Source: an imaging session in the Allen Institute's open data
# When a mouse quit her task, the inhibitory cells of her visual cortex began to ring at 4 Hz

Seventeen minutes into a training session, a mouse stopped working. She had answered 52 of 53 changes in a striped pattern with a timely lick. She answered none of the next 251. The changes kept coming for 44 minutes, while a microscope followed 515 inhibitory neurons in her primary visual cortex.

Those neurons went on seeing. Their first quarter-second of response shrank only modestly, and they still reported almost perfectly which pattern was on the screen. The main difference lay in the seconds that followed. An ignored change was often trailed by a brief rhythm of about four beats per second, and then by a lull across most of the inhibitory network. Meanwhile, a group of cells just under the brain's surface became more active than during the task.

## The circuit and the experiment

Inhibitory neurons set when and how strongly the cortex's excitatory cells fire. Other work divides them into families. Parvalbumin cells inhibit cell bodies, somatostatin cells inhibit dendrites, VIP cells mainly inhibit other inhibitory cells, and neurogliaform cells spread slow inhibition through the upper layers. This mouse, an adult female, made the calcium indicator jGCaMP8s in inhibitory neurons generally. The families are therefore mixed here, and any identity given to a cell is a guess.

The cells lay in eight planes, each 400 µm wide, at nominal depths of 22 to 288 µm, roughly layers 1 to 3. Each plane was imaged about 11 times per second, and cells visible in two planes were counted once. Activity is given as ΔF/F, fluorescence above a cell's baseline, and differences in it as percentage points. The neuropil, the mesh of labelled axons and dendrites between the cell bodies, gives a pooled signal of the inhibitory network.

The task was an early stage of change-detection training. A stationary grating stayed on the screen and turned by 90° at unpredictable times, at least 6.8 seconds apart. A lick within a second earned water. By convention, the 0° and 180° gratings are called vertical here, and the 90° and 270° gratings horizontal.

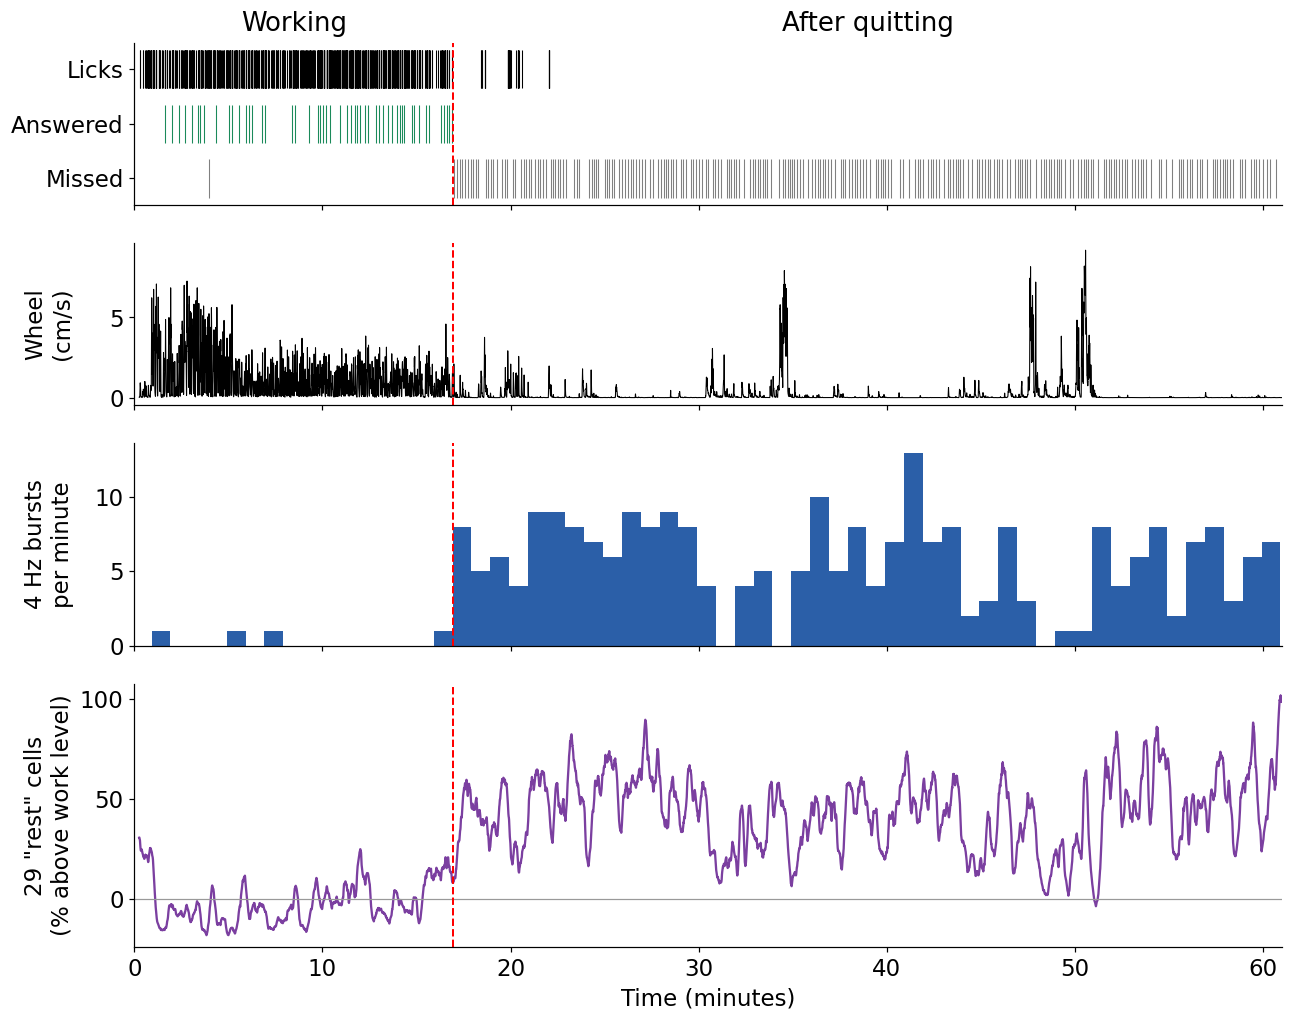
*The whole session. The dashed line marks the last answered change. Rhythmic bursts and the activity of 29 superficial "rest" cells rise there. Bursts fall away when the mouse stirs, and the rest cells dip just afterwards.*

While she worked, the mouse was an impatient beginner. She spoiled 131 trials by licking early and licked on 7 of 12 sham trials, in which the grating stayed put. Spontaneous licking alone would have caught about 43% of changes. She caught 98%, with a median delay of 0.49 seconds, so she was using the stimulus. She quit after earning about half a millilitre of water. The wheel under her moved 55% of the time before that point and 8% afterwards. Quitting thus meant less movement and presumably less arousal as well as less interest, and this session cannot pull those apart.

## 1. Ignored changes set off a late 4 Hz rhythm

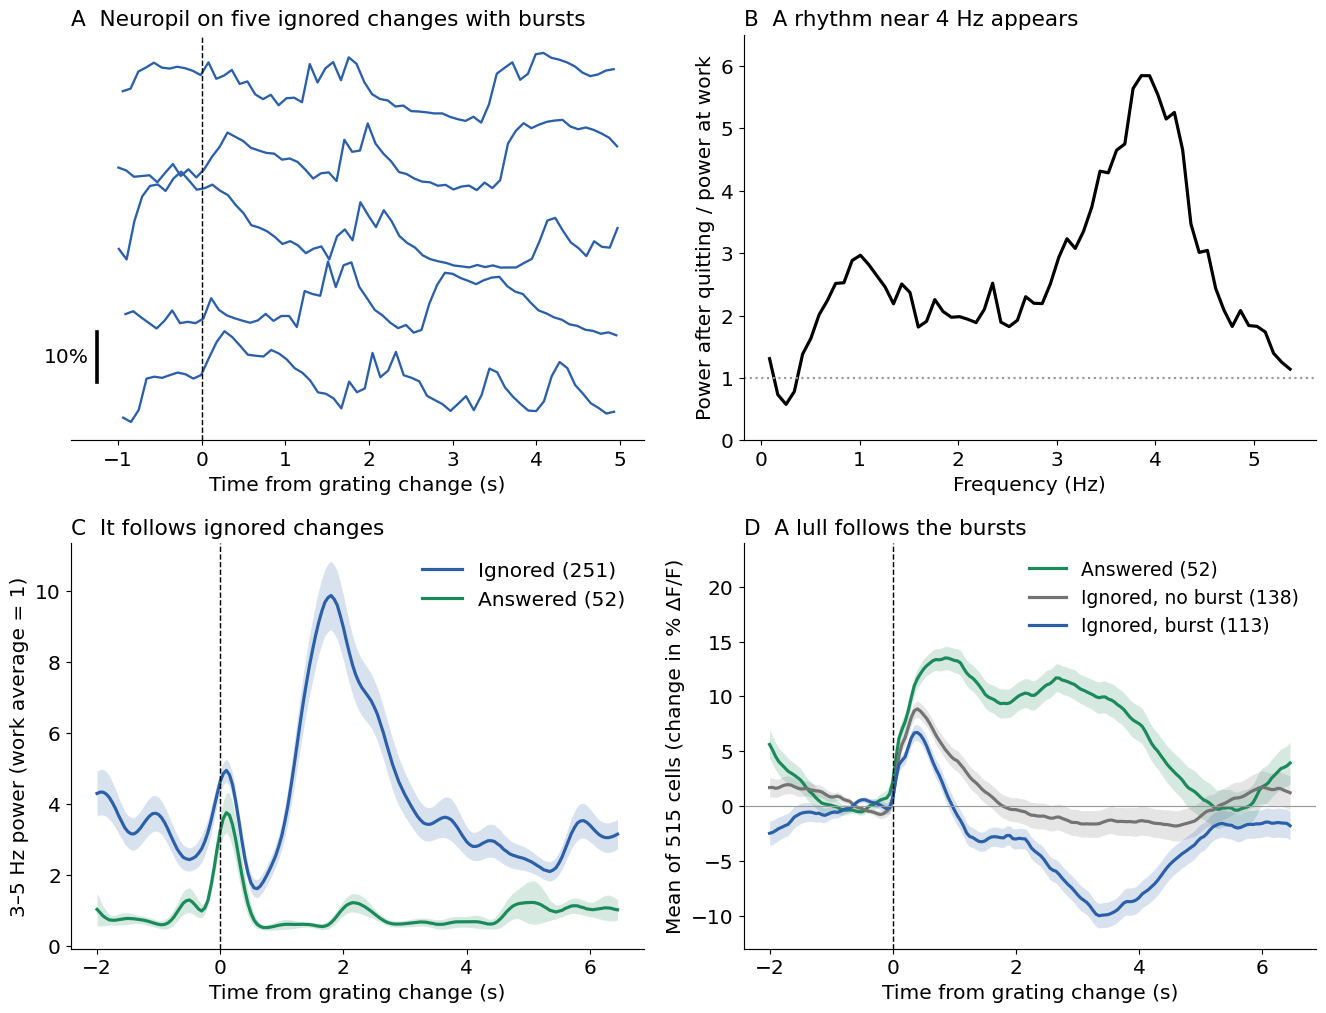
*A: five clear examples of bursts, between 1 and 3 seconds, scaled to the raw signal. B: neuropil fluctuations after quitting, relative to work. C: rhythm strength around a change; the blip at zero reflects the sharp rise of the visual response. D: mean activity of the cells, both orientations pooled. Shading is the standard error across trials.*

After the mouse quit, the inhibitory network began to pulse. The neuropil's power rose almost sixfold at 3.9 Hz, against twofold at 2 Hz and threefold at 1 Hz. The rhythm came in bursts of a few beats, lasting roughly a second. Counting as a burst any stretch of at least 0.75 seconds in the session's top tenth of 3–5 Hz power, there were 0.3 bursts per minute during work and 5.7 afterwards. They reached that rate within the first minute.

Grating changes triggered bursts, but only after a wait. The visual response peaked at 0.4 seconds and the rhythm at 1.8 seconds. A burst came 1 to 3 seconds after 45% of ignored changes, compared with 18% in an equal window before them. It followed 4 of 31 sham trials after quitting, and none of the 52 answered changes. A stricter definition of a burst halved the 45% but kept the contrast.

Most of the network took part. Of the 515 cells, 442 followed the beat measured in other planes, about 80% or more at shallow, middle and deep levels alike. All but two of them brightened in the same half of the cycle. That argues against breathing or brain movement, which should push some cells into focus and others out. Nor was this a faster vibration disguised by slow imaging: planes scanned at slightly different moments showed the lags expected of a true 4 Hz wave.

Bursts favoured stillness. They followed 109 of 198 ignored changes when the wheel stayed still, and only 4 of 53 when it moved. Yet the rhythm's power in motionless moments was still 2.8 times higher after quitting than during pauses in the task.

Electrical recordings have found a similar 3–5 Hz oscillation in mouse visual cortex. It can be evoked by visual stimuli, at high as well as low arousal, and makes neurons less responsive (Einstein et al., 2017). It has been tied to the loop between cortex and thalamus (Nestvogel and McCormick, 2022). The bursts here are probably the same phenomenon, seen through the inhibitory cells. The delay suggests a rebound: as the visual response dies away, the thalamus may slip into rhythmic firing. That is a guess, because the thalamus was not recorded. Familiar stimuli also promote such rhythms (Kissinger et al., 2018), but growing familiarity would hardly produce so sudden an onset.

## 2. The rhythm is followed by a lull in inhibition

An answered change kept the inhibitory cells active for about four seconds, while the mouse drank and shuffled. At 3 to 4 seconds they stood 9.4 points above their starting level. After an ignored change they averaged 4.9 points below it, losing about a quarter of their activity. At that time 374 cells (73%) were reliably below their starting level and 13 were above it. The trough came at about 3.4 seconds. Sham trials produced no lull.

That average blends two cases, because horizontal stripes hold the cells at a higher level (section 6). Activity fell by 10.7 points after a change to vertical, and merely returned to its starting level after a change to horizontal. Both nevertheless dipped below the level they reached by 6 seconds, by about 3 and 6 points respectively.

The lull went with the bursts. Activity fell by 9.2 points after changes with a burst and by only 1.4 after those without. About 4 points of that gap remained once starting level, orientation and movement were allowed for. Spontaneous bursts were also followed by a trough about 1.4 seconds later. But activity on burst trials was already lower before the rhythm began, so a burst may mark the downturn without causing it.

Blood is a serious rival explanation, because gratings can dim even an activity-independent fluorescent label in visual cortex (eLife, 2025, PMC12119086). Such shading should dim a cell about equally whether it is busy or idle. Here the cells' most active moments lost about 8% of their light, and their quietest moments about 3%. Blood may therefore explain part of the lull, but probably not all.

Since so many inhibitory cells dip together, the likeliest cause is a withdrawal of their shared excitatory drive. If so, the lull is a quiet spell for the whole local circuit, and the excitatory cells gain no freedom from it.

## 3. Some superficial cells are most active at rest

Among the 128 cells in the two shallowest planes, in and near layer 1, 29 became more than 20% brighter in the ten minutes after quitting than in the ten minutes before. Only two dimmed by as much. These "rest" cells, picked for their rise, gained a median of 35%, while the neuropil around them gained less than a tenth as much light. The gain was 37% when only motionless, lick-free moments were compared.

The rest cells sat about 15% above their working level during the mouse's last 80 seconds of work, and 47% above it half a minute after her last answer. Her last 12 answers were slow too, at 0.67 seconds. The early rise is only a hint of a warning sign: it happened once, just as the focus began to drift.

The rest of the hour gave an independent test. In motionless moments, 27 of the 29 cells were more active after long stillness than soon after fidgeting, by a median of 28%. Movement itself did not switch them all off, since a third were as active in her rare runs as in long stillness. Their activity followed the strength of the 4 Hz rhythm from one ten-second stretch to the next (rank correlation 0.57). They also beat with it about 1.7 times as strongly as their neighbours.

Deeper cells seemed to show an even larger reorganisation, with 71 of 205 brightening and 22 dimming. Much of that was an illusion. Cells visible at both 230 and 252 µm dimmed by 15% in one plane while brightening by 18% in the other, the mark of a slowly shifting focus. Drift may inflate the rest cells' first step too. But they switched back and forth within seconds, and after the first 22 minutes their activity was unrelated to that shift.

Inhibitory subtypes are known to differ in their preferred brain state. One subtype of putative neurogliaform cell and one type of layer 1 VIP cell are most active during synchronised stillness, and subtypes that favour this state lock most tightly to its oscillations (Bugeon et al., 2022). The rest cells could be either. Neurogliaform cells would dampen the upper layers just when the animal stops using what it sees, whereas VIP cells would mainly quieten other inhibitory cells.

## 4. Water the mouse does not lick for still rouses the circuit

After every ten misses, the apparatus gave a free drop of water along with an additional change. The mouse licked for the first three drops and none of the last 22, yet her cortex registered those too. From 0.5 to 3 seconds the inhibitory cells averaged 7.8 points above their starting level, against 0.6 below for ordinary ignored changes. Over a quarter of the cells were reliably more active, and the late 4 Hz power was less than half its usual size.

The rest cells went the other way. They were 11 points lower 5 to 15 seconds after a free drop, whereas ordinary changes left them unaltered over that period.

This looks more like arousal than a reward signal. The mouse twitched the wheel after 13 of the 22 drops, compared with 18% of ordinary changes. On the nine trials without a twitch, the extra excitation was small and unreliable. Probably the click of the valve or the drop itself briefly alerted her. The same event pushed both the rhythm and the rest cells towards their working levels, so one arousal signal may govern both.

## 5. The visual response survives quitting and grows with depth

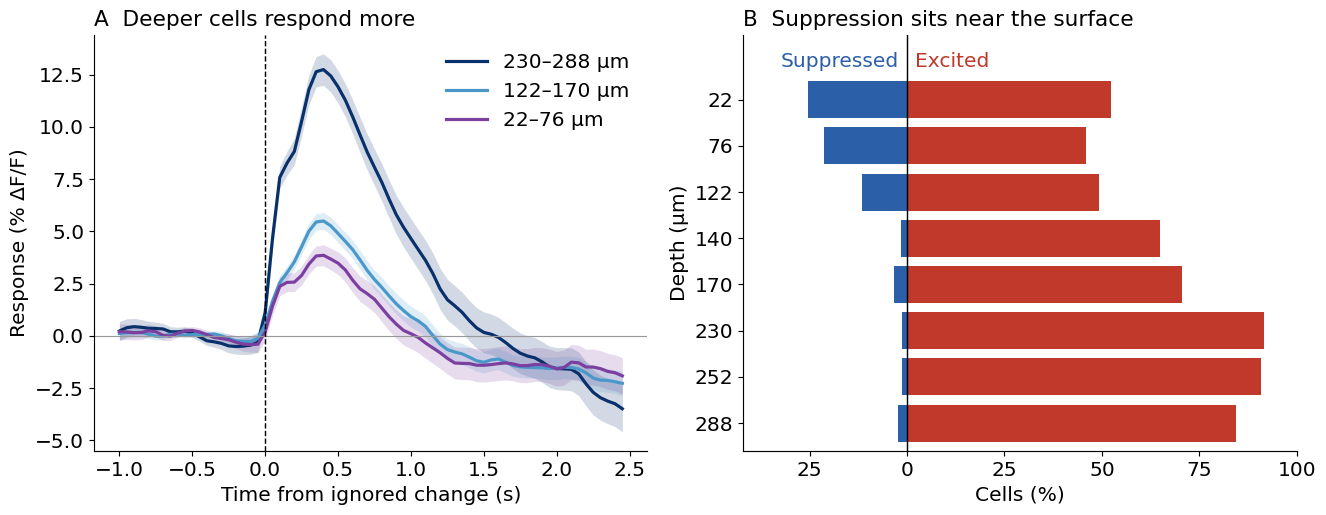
*Responses to the 251 ignored changes. B counts cells reliably excited or suppressed 0.1 to 0.8 seconds after the change.*

The inhibitory cells began responding within about a tenth of a second. Over the first quarter-second, before most licks, they rose by 5.7 points for answered changes and 4.6 for ignored ones, a modest drop at the edge of statistical reliability. The same cells responded strongly in both conditions (correlation across cells 0.87). Only later, as licking and movement began, did the responses clearly diverge. The mouse's failure to answer was not a failure of the signal to reach visual cortex.

Ignored changes excited 359 cells (70%) and suppressed 43 (8%). At 230–288 µm, 90% were excited and just 3 of 205 suppressed. At 22–76 µm, 49% were excited and 23% suppressed, and the mean response was less than a third as large. Suppression held up on independent trials, although the count depends on how the brightening neuropil is subtracted. By 1 to 2 seconds, the suppressed cells had lost about six times as much light as the neuropil around them.

This gradient fits the known mixture of families. Parvalbumin and somatostatin cells, which lie below layer 1, are almost always excited when they respond to gratings. The families common near the surface include both excited and suppressed members (Bugeon et al., 2022). Deeper cells probably receive stronger feedforward drive and inhibit some of those above them.

Distance mattered little to the cells' moment-to-moment fluctuations. In the still mouse, 93% of pairs were positively correlated, with a mean of 0.25, some of it possibly shared neuropil light. Within a plane, correlation fell only from 0.31 for neighbours closer than 50 µm to 0.27 beyond 300 µm. Cells more than 200 µm apart in depth averaged 0.21. Much of the network's input probably spans the whole imaged volume.

## 6. Horizontal stripes hold inhibition at a higher level

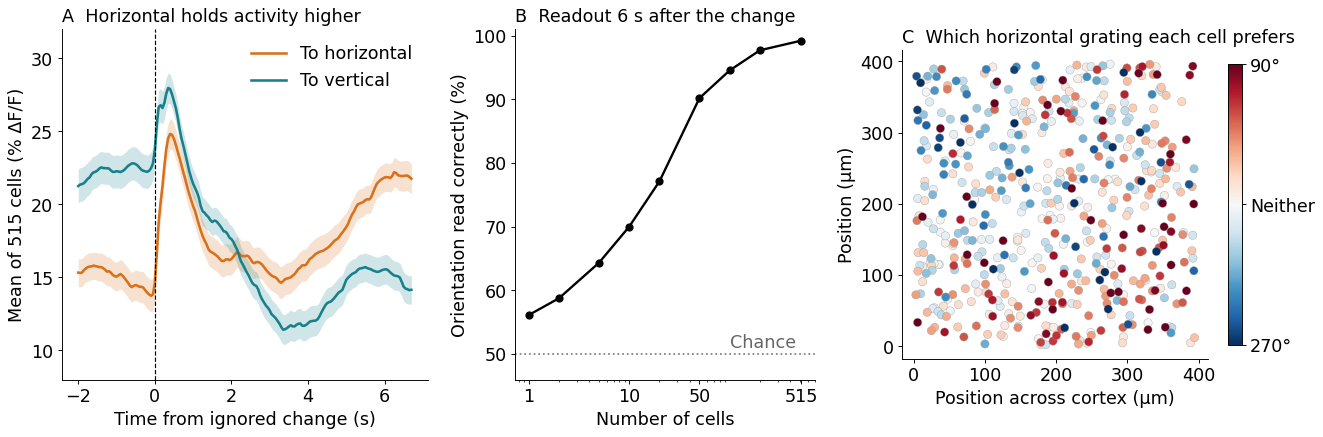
*A: the curves swap places because each change replaces one orientation with the other. B: accuracy on held-out trials, using random sets of cells. C: all planes seen from above, coloured by preference between the two horizontal gratings.*

The stationary patterns did not fade from the cortex. Six seconds after an ignored change, the population averaged 21.5% ΔF/F under horizontal stripes and 15.3% under vertical ones. That gap is about as large as the response to the change itself. The bias was lopsided: 230 cells were reliably more active under horizontal stripes and only 19 under vertical ones.

The difference persisted when the mouse was motionless, and had the same sign in each fifth of the period after quitting. It was also present during work, at 15.4% against 7.2% in the second before a change.

Single cells were poor witnesses of orientation. Only eight separated the two by more than one standard deviation of their trial-to-trial variation. A random cell gave the orientation correctly on 56% of trials, where chance is 50%. Ten cells gave 70%, fifty gave 90%, and all 515 gave 99%. A readout learned from ignored changes was right on all 52 answered ones, so the code for the standing pattern was shared between the two states.

Many inhibitory cells are known to pool input from nearby excitatory cells with varied preferences. Pooling would weaken each cell's tuning while exposing any bias common to the neighbourhood. This patch of cortex may therefore simply receive more sustained drive from horizontal stripes. With only four pictures, the placing of the bars could also matter. So could eye movements, unmeasured here, which refresh the retinal image differently for the two orientations.

## 7. The cells also tell apart gratings of the same orientation

The 90° and 270° gratings have the same orientation. A half-turn presumably just moves the light and dark bars. Six seconds after the change, the population nevertheless distinguished them on 99% of trials, and the two vertical gratings on 97%. For the horizontal pair, 210 cells had a reliable preference. About 40 separated them by more than one standard deviation, five times as many as did so for orientation. The preferences repeated between the earlier and later ignored trials (correlation 0.80), and held whichever grating had come before.

These preferences formed a faint map. In the quarter of cells at one end of a diagonal across the field, 75% favoured the 90° grating. At the other end, 37% did. The gradient was loose among cell bodies (correlation with position 0.25) and clear in the neuropil (0.72). The vertical pair produced no reliable gradient among cell bodies.

Neighbouring points in visual cortex look at neighbouring points in the world, so the gradient is probably the footprint of the bars themselves. Inhibition here is broadly shared, yet it retains local detail about a pattern the animal has stopped answering.

## What this session suggests

In this one mouse, the inhibitory network carried the stimulus and the animal's state side by side. The fast response and the code for the standing grating survived quitting largely intact. The state showed in the aftermath of each change and in a minority of cells near the surface. The triggered bursts peaked after the one-second deadline for licking, too late to have caused the miss. They may instead be a sign that the visual system had already gone into idle.

